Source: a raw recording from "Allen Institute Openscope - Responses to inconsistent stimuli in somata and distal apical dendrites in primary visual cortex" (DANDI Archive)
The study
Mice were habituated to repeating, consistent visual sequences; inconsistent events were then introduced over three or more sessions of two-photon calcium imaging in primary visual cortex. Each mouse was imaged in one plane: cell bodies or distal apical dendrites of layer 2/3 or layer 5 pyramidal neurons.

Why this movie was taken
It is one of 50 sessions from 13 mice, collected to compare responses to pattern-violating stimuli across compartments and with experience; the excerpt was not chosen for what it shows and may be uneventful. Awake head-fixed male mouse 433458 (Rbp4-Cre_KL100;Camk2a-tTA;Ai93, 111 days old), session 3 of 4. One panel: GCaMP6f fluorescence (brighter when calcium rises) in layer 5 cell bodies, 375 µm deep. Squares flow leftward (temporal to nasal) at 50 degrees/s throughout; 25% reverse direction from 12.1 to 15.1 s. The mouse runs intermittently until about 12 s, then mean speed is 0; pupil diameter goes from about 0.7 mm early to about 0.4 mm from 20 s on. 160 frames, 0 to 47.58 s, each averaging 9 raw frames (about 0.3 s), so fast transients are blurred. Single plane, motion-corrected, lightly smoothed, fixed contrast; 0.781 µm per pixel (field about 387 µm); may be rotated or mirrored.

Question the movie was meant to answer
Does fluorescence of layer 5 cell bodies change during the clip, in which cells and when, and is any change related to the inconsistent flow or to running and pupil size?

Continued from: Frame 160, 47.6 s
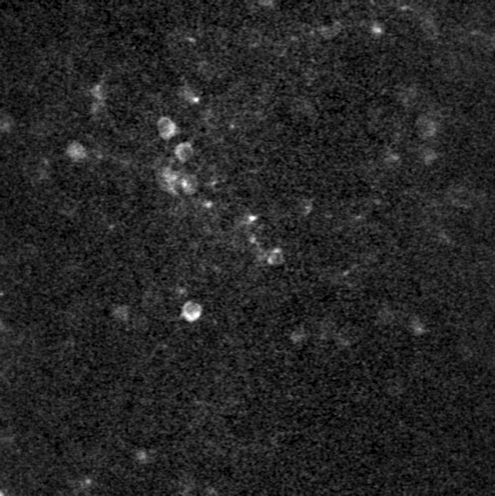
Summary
Layer 5 pyramidal neurons carry the output of visual cortex. When one fires, calcium enters, GCaMP6f brightens, and both dim as calcium is cleared. Here individual neurons fired sparsely and mostly at staggered times, probably in brief bursts. The most synchronous moment was 2.4 s, when about ten structures lit together, but neighbours in the upper-left cluster usually flared separately (3.6, 7.5, 9.3, 27.5, 28.7 s). The soma right of centre flared repeatedly, most strongly at about 5.1, 9.3 and 11.7 s, then more weakly at 13.8, 18.3, 22.4, 32.6, 33.8, 40.1 and 42.8 s. Strong events filled dendrites, as back-propagating spikes would: below the cluster at 11.1 s, upper-left flank at 19.5 s, a ring-shaped soma farther below the cluster at 21.5 s, the upper ring-shaped cell at 27.5, 35.3 and 39.8 s, and a left-flank cell at 31.7 and 40.1 s. Thin branches dimmed within one or two frames, while some somata stayed bright longer. By 47.6 s most cells were quiet. Spikes themselves were not resolved.

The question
The movie answers partly. Fluorescence clearly changes in individual somata, but no population response accompanies the reversal (12.1 to 15.1 s). The best candidate for a reversal response is a process just below the cluster, raised from 12.3 to 14.1 s and not clearly active later; its site had also burst at 11.1 s. A right-flank soma brightened at 12.3 to 12.6 s and was dim by 12.9 s; the soma right of centre flared weakly at 13.8 to 14.4 s, as it did at other times. Running and pupil size show a clearer association: events were roughly three to five times more frequent before 12 s than after 16 s. Strong bursts at 21.5, 27.5, 28.7, 31.7, 35.3, 39.8 and 40.1 s show that running, reversal and a wide pupil are not required. One reversal, coinciding with the end of running, cannot exclude cell-specific mismatch, and one change of state cannot prove a state effect. Constant flow leaves visual drive unseparated from spontaneous firing.

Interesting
First, activity fell as running stopped and the pupil narrowed, and the soma right of centre flared less strongly. Cells that fired little kept their brightness, so bleaching or a large depth shift is unlikely. In other recordings locomotion raises layer 5 activity [PMC6974354], and acetylcholine, which signals locomotion, enhances layer 5 responses [PMC11281783]. Adaptation to flow or chance could also explain the fall; confidence is moderate in the fall, low in its cause. Relating event rate to many running bouts over the session would test it.

Second, the point above the centre flashed about twenty times (for example 5.7, 7.2, 9.6, 14.7, 16.8, 20.6, 26.9, 38.6, 41.0 and 46.1 s). On average a soft glow beside it and faint branches above brightened with it, so it is probably a thick dendrite of an out-of-focus cell; I am fairly unsure, because the glow is not visible every time. Fast volumetric imaging with tracing would decide.

Third, the ring-shaped cell farther below the cluster returned to nearly the same bright level after each flare (11.7, 21.5, 24.8, 30.8 s), and other ring-shaped cells also kept a steady signal. This suggests high resting signal, from high expression or steady firing. I am fairly confident of the elevated baseline, not its cause. Targeted recording with a calcium-insensitive reference fluorophore would separate them.

